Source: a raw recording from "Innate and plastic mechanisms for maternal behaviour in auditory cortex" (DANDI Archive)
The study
The authors image calcium in excitatory or inhibitory neurons of the auditory cortex of female mice during pure tones, recorded pup distress calls, and calls morphed to be faster or slower. They ask how much of the cortex's sensitivity to pup calls is innate, and how experience with pups and oxytocin affect it.

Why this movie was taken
It is one of many recordings made to compare sound responses before and during co-housing; this excerpt was not chosen for its content. Mouse NV36 (C57BL/6), a virgin female co-housed with a mother and litter, was imaged in vivo 24 h after she first retrieved pups. Pup calls with changed intervals between syllables were played; the session name includes 61f, listed as a prototype call. Sound times are not stored. Single grey panel: two-photon imaging of a calcium indicator (type not recorded) in excitatory neurons; a cell brightens as calcium rises with firing. The 59.14 s clip (232 frames, about 0.26 s apart) comes from raw frames 1163-1396 of 2020. It has a 3-frame (0.8 s) running mean, which blurs fast events, light smoothing, fixed contrast and 1.5-fold enlargement. Motion and bleaching are not corrected; orientation may be changed; scale not recorded.

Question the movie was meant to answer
Does calcium in excitatory neurons of auditory cortex change during playback of morphed pup calls, and if so, in which cells and when?

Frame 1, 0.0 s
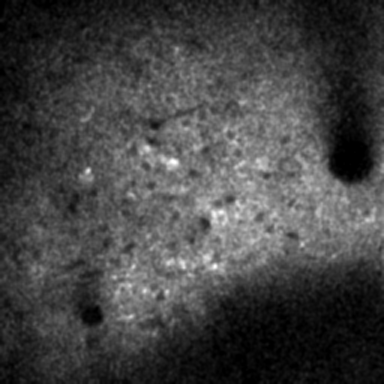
The excitatory pyramidal neurons of this awake or anaesthetised (not stated) mouse's auditory cortex receive sound-driven input from the thalamus and from one another, while local inhibitory cells, unlabelled here, limit how long and how widely they fire. Each spike opens voltage-gated calcium channels; calcium binds the indicator within milliseconds, then is pumped out over a second or so, so brightness is a slow, smeared trace of firing. The recording asks which cells respond when the gaps between pup-call syllables are altered, in a virgin female who began retrieving pups a day earlier. In other work, oxytocin and pup experience reshape the balance of excitation and inhibition in this cortex.

At this moment the network looks mostly quiet. The neuropil, a felt of labelled dendrites and axons, gives a diffuse glow, and only a few somata stand out, including a ring-shaped one beside a dark gap, its nucleus probably excluding the indicator. Those cells may be active or simply rich in indicator; one frame cannot separate the two. Small dark spots are probably unlabelled or dim cell bodies and capillaries cut across. The large round voids and the broad dark flank are probably blood vessels, whose haemoglobin absorbs light and shadows the tissue beneath.

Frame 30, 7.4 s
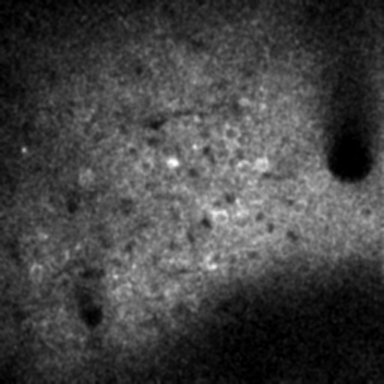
Single excitatory cells and processes already take turns here, with no field-wide calcium surge that would point to a strong shared response. A soma-like body near the thin dark vessel, a little beyond the compact, steadily bright soma, rises as the excerpt opens, is brightest between about 0.3 and 0.8 s and is back near its resting level by 2 s. This rise and fall over a second or so fits a short burst of spikes followed by calcium clearance and release from the indicator.

The main event comes at 3.8–4.6 s, when a long, thin process lights along much of its length, running beside the thin vessel toward the upper margin. It is probably a dendrite, perhaps from a cell above or below the plane. A crescent-shaped spot close to the steadily bright soma brightens from about 3.3 s and is lost after 5.1 s, and a small point on the sparsely labelled side flashes with it. Calcium entry into one branching neuron, or into several cells sharing an input, could explain this joint lighting; the plane does not show which. The thin vessel, dark cells and ringed somata keep their outlines meanwhile, so a change of focus is not needed to explain it. The steadily bright soma and ring-shaped neuron hold their brightness throughout, which fits high indicator content or sustained firing. Without sound times, none of this can be tied to a call.

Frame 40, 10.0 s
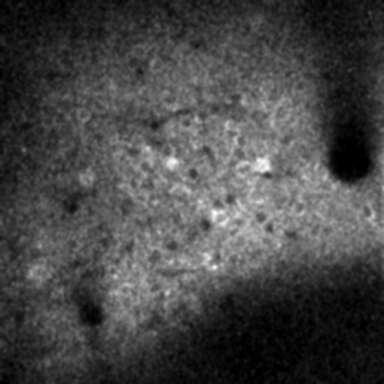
The clearest event is a local calcium transient in a small process at the sparsely labelled side of the tissue, far from the large vessel. This point, much smaller than a soma, is faint at 7.4 s, brightest around 7.9–8.2 s, fading by 9.2 s and nearly gone at 10.0 s. A rise within about half a second and a decay over a second or so fit calcium entering and then being cleared. It is probably a dendrite or axon crossing the plane, so its parent cell cannot be identified.

Toward the end several other sites join in briefly. The body near the thin vessel that was lit in the first second shows a second, weaker transient at about 9.7 s. Of the pair toward the large vessel, one soma becomes brighter and more filled at 10.0 s while its ring-shaped partner does not, which points to firing in that cell. The thin vessel and round void keep their outlines, so movement is an unlikely cause. The neuropil rises only about 4%, too little and too briefly to call a network surge, though it leaves room for weak shared input.

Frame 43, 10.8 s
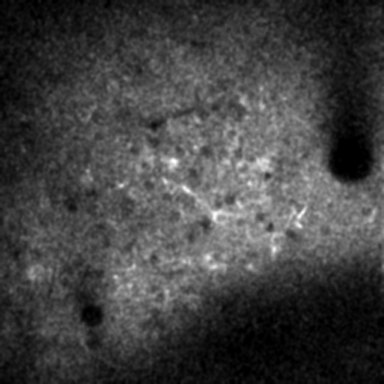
A dendrite running toward the ring-shaped neuron beside the dark gap probably takes in calcium here. The thin process begins to rise at about 10.0 s, is plain by 10.2 s and peaks near 10.5 s, with its segments rising together rather than in sequence. By 10.8 s it appears to run on to that neuron's edge, yet the soma itself does not brighten. It may be the ring neuron's dendrite carrying a local event, or a dendrite of another cell that passes close by. Fast joint filling along its length fits a dendritic calcium spike or spikes travelling back from a soma; frames 0.26 s apart, blurred by averaging, cannot separate them.

Forked processes near the large vessel begin to brighten by 10.8 s, probably a second dendrite or set of dendrites taking in calcium. The thin vessel, the round void and the ring neuron's rim keep their outlines through all of this, so a slide of the focal plane is not supported. The filled soma of the pair dims from 10.2 s, as expected if calcium from its brief firing is being cleared.

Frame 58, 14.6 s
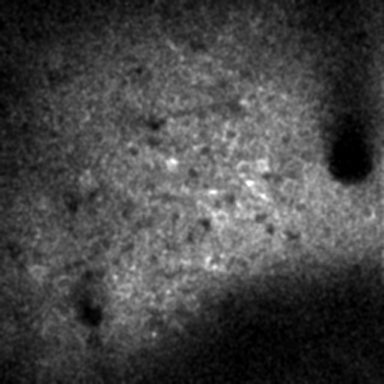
Fine processes in the excitatory network light up and go dark within a second or so, while the cell bodies around them barely change, so brief calcium entry into dendrites or axons is the best reading. The dendrite leading to the ring-shaped neuron has nearly vanished by 11.3 s, but the forked processes near the large vessel peak at about 11.0 s, stay bright at 11.3 s and are almost gone by 12.0 s. Their rise is faster than their fall, as expected when calcium enters quickly and is then cleared. Nearby somata, dark cells and the thin vessel keep their outlines through both losses, which argues against movement.

By 14.6 s, different processes brighten: an oblique, beaded one below the soma pair and a short one near the ring neuron. They may be dendrites of cells outside the plane. A faint segment of another process also shows near the upper margin. Somatic activity shows no shared surge.

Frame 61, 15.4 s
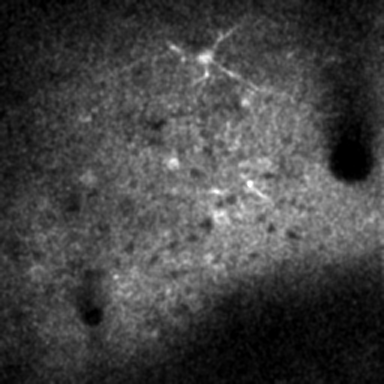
A single excitatory cell near the upper margin of the labelled tissue probably has a large calcium event, filling a compact central body and several radiating dendrites together. One branch segment is already faintly visible at 14.6 s; the body and other branches emerge at 14.8 s, are bright by 15.1 s and stay bright at 15.4 s. With the running mean, this could be a near-step rise. A burst of spikes travelling back into the dendrites could light them so nearly together. The bright centre may be a soma or, seen end-on, the point where a deeper pyramidal cell's apical dendrite splits into its tuft; in visual cortex, tuft branches of one layer 5 neuron usually light together (PMC6974354).

The brain may also move a little: at 15.1–15.4 s the fine outlines lose about 5–8% of their contrast, most clearly at the lower tissue edge and in the soma pair, while the thin vessel and round void hardly change. So small a shift is unlikely to create the whole star, but it could help expose some branches. The oblique process below the pair becomes continuous, then dims by 15.4 s, suggesting that its beads belonged to one dendrite. The neuropil shows no shared surge.

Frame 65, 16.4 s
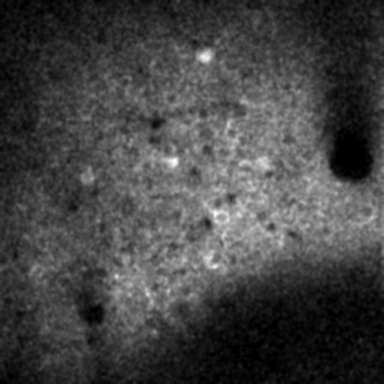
The star-shaped neuron keeps a calcium-bright core while its branches disappear. All of them dim from about 15.6 s, and only a stub of one remains at 16.1 s, yet the central body stays bright and compact at 16.4 s. Fine dendrites, with their large surface for their volume, can clear calcium faster than a thick trunk or soma; slower rise and decay in somata than in dendrites has been reported in layer 5 cells of visual cortex (PMC6974354). Movement does not explain the loss well. The fine outlines of the field are still slightly weakened while the branches fade, and recover only toward 16.4 s, after most of them have gone. The core's persistence across that recovery favours a real calcium rise.

The oblique dendrite below the pair fades first along its shaft, while one bead lasts until 16.1 s, perhaps a segment crossing the plane steeply. No shared surge appears in the neuropil.

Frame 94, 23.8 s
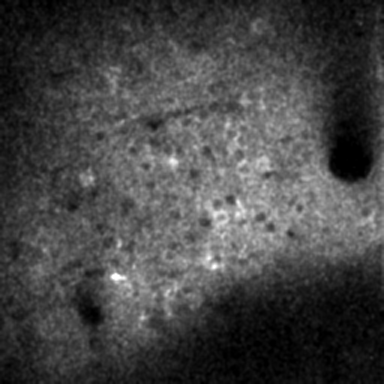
Individual excitatory cells or processes take turns showing calcium transients, with no shared surge across the neuropil. The star-shaped neuron's core is much dimmer by 17.7 s and close to baseline by 18.9 s, a 1–2 s decay that fits calcium clearance after a burst; a small rebound near 19.7 s suggests a few more spikes. A point just beside the ring neuron lights at about 17.9 s and stays bright until about 20.7 s, and a spot near the lower tissue edge flashes at 18.2–18.9 s.

A soma-like body near the thin vessel, absent at 18.9 s, is brilliant at 20.0 s, shrinking at 21.2 s and near baseline by 22 s. The bright soma near it persists throughout, so focus is an unlikely cause. It is the same site that was lit in the first second and weakly near 9.7 s, so it fires intermittently, so far at intervals of about 10 s.

A ringed soma at the upper margin brightens at 22.8–23.8 s and a bead below the ring neuron at about 23.6 s. By 23.8 s a short process or small soma beside the round void is strongly lit, rising from about 23.3 s where only a faint point showed before, probably through new calcium entry. Processes above the thin vessel begin to light then too; the vessel itself does not change, so activity explains them better than movement.

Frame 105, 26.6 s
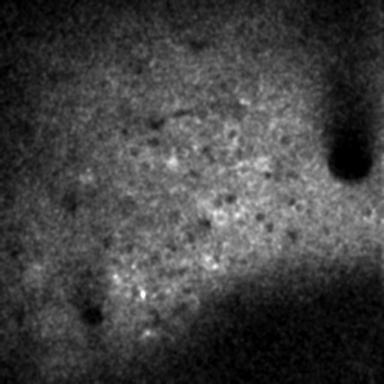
The site beside the round void is probably clearing calcium after a brief burst. Its glow shrinks steadily from 23.8 s to a small point by about 25 s and is weak by 26.1 s, while the surrounding outlines stay the same, so a real transient fits.

A cell at the lower tissue edge shows a nearly complete ring at 24.8 and 25.1 s, with a short process above it pointing toward the ring neuron, probably a dendrite; by 25.6 s the process is gone. Its rise and loss within less than a second fit brief calcium entry. The soma of the pair nearer the large vessel brightens at about 25.3–25.9 s while its ring-shaped partner stays level, as it did near 10 s, so that cell has probably fired again. A ringed soma near the upper margin glows over the same second. The thin vessel, void and dark cells keep their outlines, so these scattered events need no change of depth.

By 26.6 s, two small processes or cell parts near the void have lit strongly, absent at 26.1 s, probably through calcium entry. Activity remains local, with no neuropil surge.

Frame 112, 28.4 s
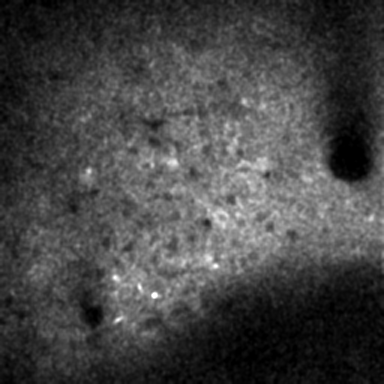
The fine processes beside the round void hand over from one set to another, probably as one group clears calcium and another takes it in. The two lit at 26.6 s fade by 27.1 s and are essentially gone by 27.6 s, a decay that fits calcium removal. Near them, a round spot, a short oblique process and a third streak closer to the void then emerge from about 27.9 s and are strong by 28.2–28.4 s. They could be branches of one neuron or separate processes driven together.

The round spot outshines everything around it, which makes calcium entry there likely. The thin vessel and dark cells beside the void keep their contrast; only the outlines around the ring neuron soften slightly near 28.2 s, hardly more than noise, so a change of depth is not needed to explain the handover. A faint process also reaches the ring neuron by 28.4 s, perhaps its dendrite. No neuropil surge accompanies these changes.

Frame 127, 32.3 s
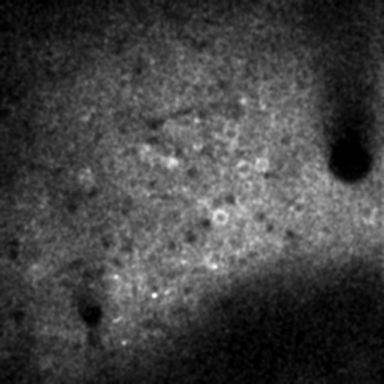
The soma-like body near the thin vessel probably fires another burst. It is inconspicuous at 29.7 s, brilliant by 30.2–30.5 s, smaller at 31.0 s and only a faint glow by 32.3 s. The steadily bright soma near it stays level, so a rapid calcium rise and clearance over about 2 s fit better than movement. This is the site that lit near 0.6, 9.7 and 20 s, so it continues to fire at intervals of about 10 s.

The star-shaped neuron fires again: its core and the same radiating branches are visible from 28.7 s and brightest at about 29 s, but only a diffuse core remains at 29.7 s. The same arbor lighting twice, while the thin vessel and other outlines stay constant, supports real dendritic calcium entry. Two small processes on the sparsely labelled side and a spot near the lower tissue edge, lit once before near 18 s, also light at about 29 s and are mostly gone by 30.2 s.

Beside the round void, the spot, oblique process and streak dim, then brighten together again from about 30.3 s to a peak near 31 s before fading. The same three sites repeating together suggest branches of one neuron or a small group sharing input. The neuropil shows no surge.

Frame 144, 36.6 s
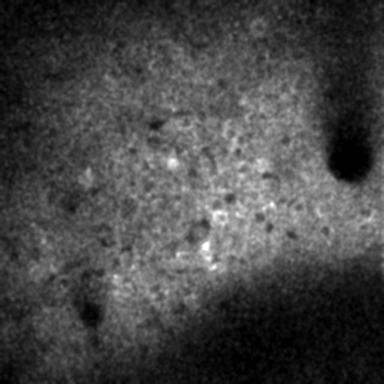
A process above the cell at the lower tissue edge probably takes in calcium at the end of this interval. It is not distinct at 35.8 s, but by 36.6 s a bright bead and a short chain run down to that cell, much brighter than its soma. It lies in a different place from the short process seen near 24.8 s, so it is probably another branch or another cell's dendrite. The steadily bright soma, ring neuron and round void do not change, so a local calcium rise fits.

Earlier, a small spot between the soma pair and the upper margin flashes at 35.1 s, weakens by 35.8 s and is gone at 36.6 s, consistent with a brief transient. Two stretches of a curved process below the large vessel brighten over the same second and fade together. They probably belong to one dendrite whose middle is too thin or too far from the plane to show, and joint calcium entry explains them without movement. The active spots beside the void have faded, and the neuropil still shows no shared surge.

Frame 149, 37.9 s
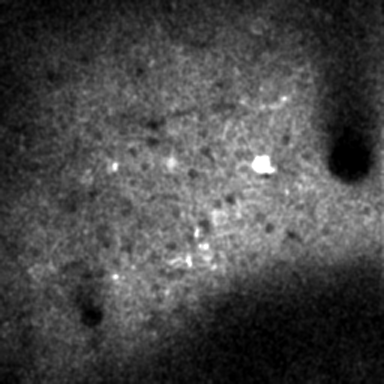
The soma of the pair nearer the large vessel probably fires a strong burst, the clearest somatic calcium event so far. It is diffuse until 37.1 s, slightly brighter at 37.4 s, saturating by 37.6 s and fuller at 37.9 s, so with the running mean the true rise could be nearly a step. Its ring-shaped partner and the dark cell just below barely change, so axial movement cannot readily explain it. Display clipping hides the peak.

From 37.4 s, fine processes also light beside the dark gap, near the lower-edge cell and toward the upper margin; a spot on the sparsely labelled side joins at 37.6 s. The neuropil rises with them by about 7% at 37.9 s, more than at any earlier moment, while the dark vessel flank does not. This is modest, but it favours shared input, from sound or a change in arousal, over a chance coincidence. The fine outlines of the field stay sharp, so a depth shift is not needed. The process above the lower-edge cell stays bright until 37.1 s, then shrinks to beads, probably through calcium clearance.

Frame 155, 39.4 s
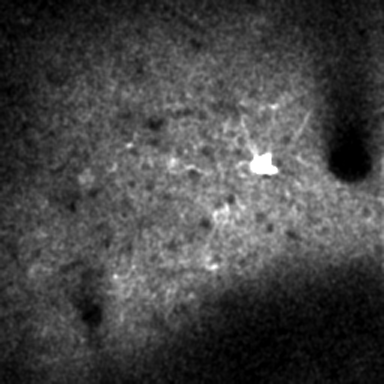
The bursting neuron of the pair probably fires a second, larger burst. After the first, the unsaturated fringe around its soma peaks near 38.1 s and falls until 38.7 s, then climbs from 38.9 s and more than doubles its earlier peak by 39.4 s; the saturated soma swells at the same time. At 39.2 s a stout process emerges from it, and by 39.4 s this extends as a thin dendrite toward the upper margin. Back-propagating spikes would reach a proximal dendrite within milliseconds, so its appearance with the second rise, and not the first, fits stronger spiking that drives more calcium into the branch. A separate streak toward the large vessel and a wavy process on the pair's other side appear together with it; they may be its other branches or other cells. The field's outlines remain steady, so movement is not the likely cause.

Near the large vessel, another soma shows a ring at 38.1 s, brightens on one side by 38.4–38.7 s, then shrinks to a spot and disappears by 39.4 s, probably a brief transient. The processes beside the dark gap and near the lower-edge cell mostly fade by 38.7 s, consistent with clearance. The small neuropil rise seen at 37.9 s has also subsided.

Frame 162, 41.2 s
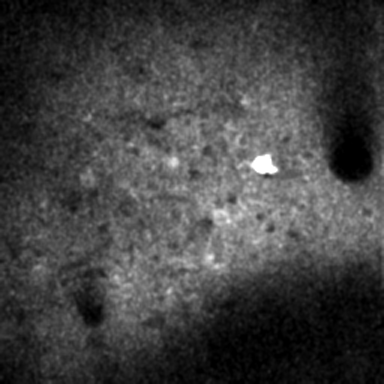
The bursting neuron of the pair begins to clear its calcium as soon as its second burst ends. The soma still looks saturated at 41.2 s, but its clipped area has shrunk by about a fifth since 39.4 s, and the unsaturated fringe around it has lost more than half its extra light, halving in roughly 1.3 s. That is close to the decay of the smaller transients, so the steady saturated look comes mainly from a peak far above the display ceiling and does not show that firing continues.

Its dendrite shortens to a stub by 39.9 s and is gone at 40.5 s. Thin branches can clear calcium sooner than a soma, and the wavy process and the streak toward the large vessel fade at about the same time, as expected if all took in calcium together. A faint process reappears between the ring neuron and the lower-edge cell by 41.2 s, too weak to call firing. The neighbours do not join the burst, and the neuropil shows no surge, so the event's decline is essentially one cell's.

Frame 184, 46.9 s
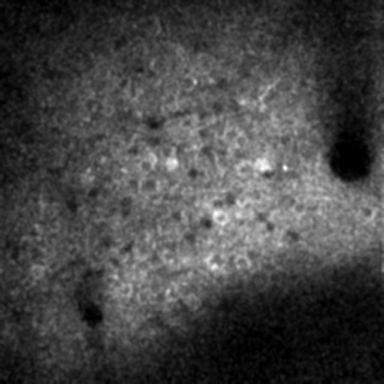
The bursting neuron of the pair steadily clears its calcium load. Its saturated soma shrinks without a pause from 42.2 to 45.1 s, drops mostly below clipping by 45.8 s and is only moderately bright, with a diffuse edge, at 46.9 s, about 7.5 s after its second burst. The smooth fall argues against another large burst in this interval. Where the signal can be read below the display ceiling, first at the fringe and now in the soma, it halves in little more than a second. The long bright tail therefore probably reflects a very high peak more than unusually slow pumping, although some slower clearance in the soma cannot be excluded because its peak is hidden.

By 46.9 s a forked process near the upper margin and a compact spot between this neuron and the large vessel have appeared. The fork lies on the path of the long process that lit near 4 s, so that dendrite is probably taking in calcium again, and the spot's brightness makes calcium entry there likely. Many somata look like slightly crisper rings at the same moment, including two at the lower tissue edge, through a small change of focus or a weak shared calcium rise.

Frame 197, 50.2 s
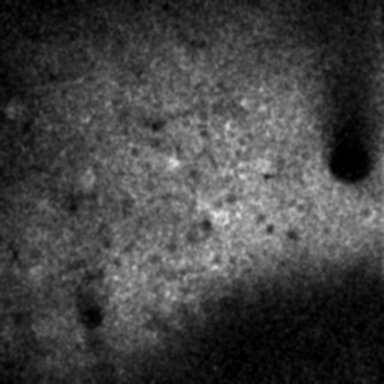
The long dendrite beside the thin vessel lights along its length again. Its fork near the upper margin is joined at 47.1–47.4 s by the branch running beside the vessel, and the crescent-shaped spot close to the steadily bright soma brightens with it; both are mostly gone by 47.9 s. This is the same combination that lit near 4 s, so these structures probably belong to one neuron or to cells driven together. The crescent lies nearer the steady soma than the body that flashed near 20 and 30 s and is a different site. The neuropil rises by about 4–5% at the same moment, leaving room for weak shared input. The compact spot toward the large vessel fades over about a second, as expected for calcium removal.

The bursting neuron of the pair comes close to the end of its calcium recovery. It is near its resting level by about 49.5 s and slightly below it at 50.2 s, when the outlines across the field also lose about 5% of their contrast, so a small loss of focus probably exaggerates the last step.

A bead just below the ring neuron peaks at 49.2 s and is gone by 49.7 s, probably brief calcium entry at the site that lit near 23.6 s.

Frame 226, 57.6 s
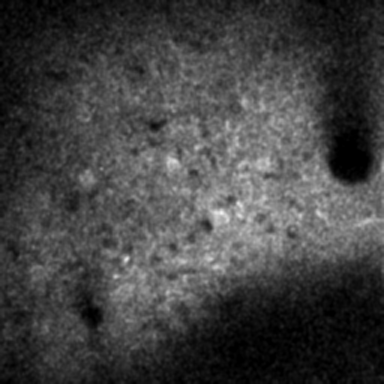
The body near the thin vessel probably fires again: it rises at 50.4 s, is brilliant from about 50.7 to 51.7 s and is gone by 52.7 s, while the steadily bright soma near it persists. Its earlier bursts came near 0.6, 9.7, 20 and 30 s, so the new one falls about two of those 10 s steps after the last; nothing was seen there near 40 s. A round soma at the far edge of the sparsely labelled side lights over the same 50.2–52 s. A straight process near the round void is lit at about 51.2 s and lost by 52.7 s, when a compact soma-like body near the lower tissue edge, briefly lit at 50.7 s as well, is brightest before fading. Small points near the upper margin and beside the steady soma light only around 53.8–54.3 s, and two more, near the large vessel and the lower edge, at 56.6 s, all consistent with brief calcium entry into fine processes.

The earlier bursting neuron of the pair is distinct again by 51.5 s, so lost focus exaggerated its dimming at 50.2 s; it shows no comparable new burst.

By 57.6 s a spot above the void is bright, probably through calcium entry, and a thin process appears below the large vessel. The field's outlines soften slightly at that moment, so a small movement may contribute. The neuropil still shows no surge.

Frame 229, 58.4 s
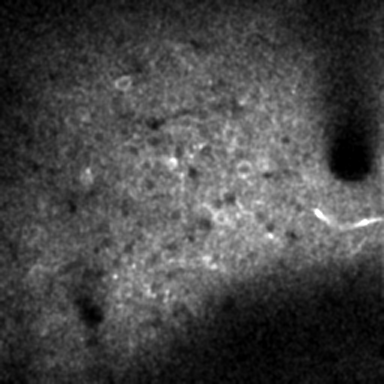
A dendrite below the large vessel probably takes in a large calcium load. Its two ends are faint at 57.6 s, rise steeply together at 57.9 s and stay bright through 58.4 s on the same curved path, so with the running mean the rise could be nearly a step. The same two stretches lit weakly together near 35.1 s, so this is probably one dendrite active a second time, now more strongly. Such joint filling fits back-propagating spikes or a dendritic calcium spike; the dimmer middle may be thinner or dip out of plane. Its parent soma is not identifiable. A branch just below it begins to light at 58.1–58.4 s, about a quarter to half a second later. A small spot beside dark cell bodies near the lower tissue edge lights by 58.1 s, perhaps part of another active process, and a ringed soma on the sparsely labelled side brightens over the same second.

The brain may have shifted slightly in depth just before: outlines across the field lose about 5% of their contrast at 57.6–57.9 s and are back by 58.4 s. The dendrite stays bright through that recovery, so strong calcium entry is the better explanation. The spot above the void is mostly gone by 58.1 s, fitting clearance. The neuropil shows no surge.

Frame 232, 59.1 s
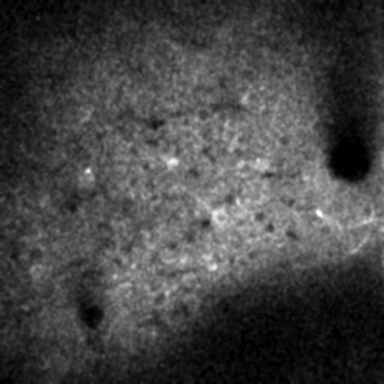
The dendrite below the large vessel loses its signal quickly, probably mainly through calcium clearance. It is still bright at 58.6 s, but by 58.9 s the stretch leading away from the labelled tissue has dropped sharply, and by 59.1 s the near end is the brighter remnant. The neighbouring branch just below it peaks at about 58.6 s and is itself declining by 59.1 s, so it is not simply taking over as the first stretch fades. A slightly later rise in a branch of the same arbor, or calcium entry into another cell's dendrite, would fit. The outlines across the field stay steady here, so a slide of the focal plane is not clearly supported, although the uneven loss along the dendrite leaves it possible.

The small spot beside the dark cell bodies weakens at 58.6 s and is gone by 58.9 s, like a brief transient, and the ringed soma on the sparsely labelled side returns toward its resting level over the same moments. The ring neuron stays in view with a faint process attached. The excerpt ends with no neuropil surge: activity was local, and its relation to the calls remains unknown.

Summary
Excitatory neurons of auditory cortex fire when thalamic and local excitation outweighs inhibition; spikes admit calcium, which the indicator reports until it is cleared over a second or so. Here activity stayed sparse: single cells or processes lit in turn, and the neuropil never rose by more than about 7% (37.9 s). A soma-like body near the thin vessel fired at about 0.6, 9.7 (weakly), 20, 30 and 51 s. Several sites lit twice in the same pattern: a long dendrite with a crescent-shaped spot (4 and 47 s), the star-shaped neuron (15.4 and 29 s), a trio of processes beside the round void (28.4 and 31 s) and a dendrite below the large vessel (35.1 and 58 s). The largest event was one soma of a pair, which fired a burst at 37.6 s and a larger one at about 39 s, stayed above the display ceiling until about 45 s and was near rest by 49.5 s, while its partner never joined in. Focus was steadier than the flickering outlines suggest; only brief, small losses of sharpness, near 15.4, 50 and 57.7 s, clearly exceeded noise.

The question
The movie answers this partly. Calcium does change in excitatory neurons during the recording, in a few cells and processes at separate times. The clearest cases are the burster, ordinary at 32.3 s, saturated at 41.2 s and back near its starting brightness at 59.1 s while its neighbours changed little, and the repeating body. The star-shaped neuron and the dendrite below the large vessel are good evidence too, because the same arbors lit twice. Whether calls caused any of this cannot be told: sound times are missing, and there is no silent comparison or marked trial. Similar numbers of local events appear in this mouse during tones before co-housing, so such sparse activity is not by itself a sign of pup calls. Weak responses could also be hidden by the running mean. In other co-housed virgins, bulk auditory-cortex responses to pup calls rose up to retrieval onset and were smaller 24 h later (PMC8387235); this clip cannot test that.

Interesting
1. The repeating body fired at steps of about 9, 10.5, 10 and 20.5 s, as if on a 10 s cycle with one beat missed near 40 s. A response to one sound in a regular playback cycle, or a slow internal rhythm, could explain this. Random timing would seldom be so regular, but the pattern was noticed afterwards and rests on five events, one weak. I am fairly sure that it is one site. Aligning the full recording to sound times, with silent blocks, would test it.

2. Groups of processes lit together and then again in the same pattern, seconds to 43 s apart, mostly without an identifiable active soma. They could be branches of single neurons whose somata lie outside the plane, or small ensembles sharing input; in visual cortex, branches of one tuft usually light together and seldom without their soma (PMC6974354). I am confident that the sites recur, unsure how they connect. Fast volumetric imaging of soma and dendrites with a calcium-insensitive second label would test it.

3. One neuron fired two strong bursts about 1.5 s apart, and its dendrite showed only with the second. Its long saturation looks like a 9 s plateau, but the unclipped fringe halves in roughly 1.3 s, so a very high peak explains most of it. Excess indicator or poor health could also contribute. Unclipped traces, repeated sessions and targeted electrical recording would separate these.

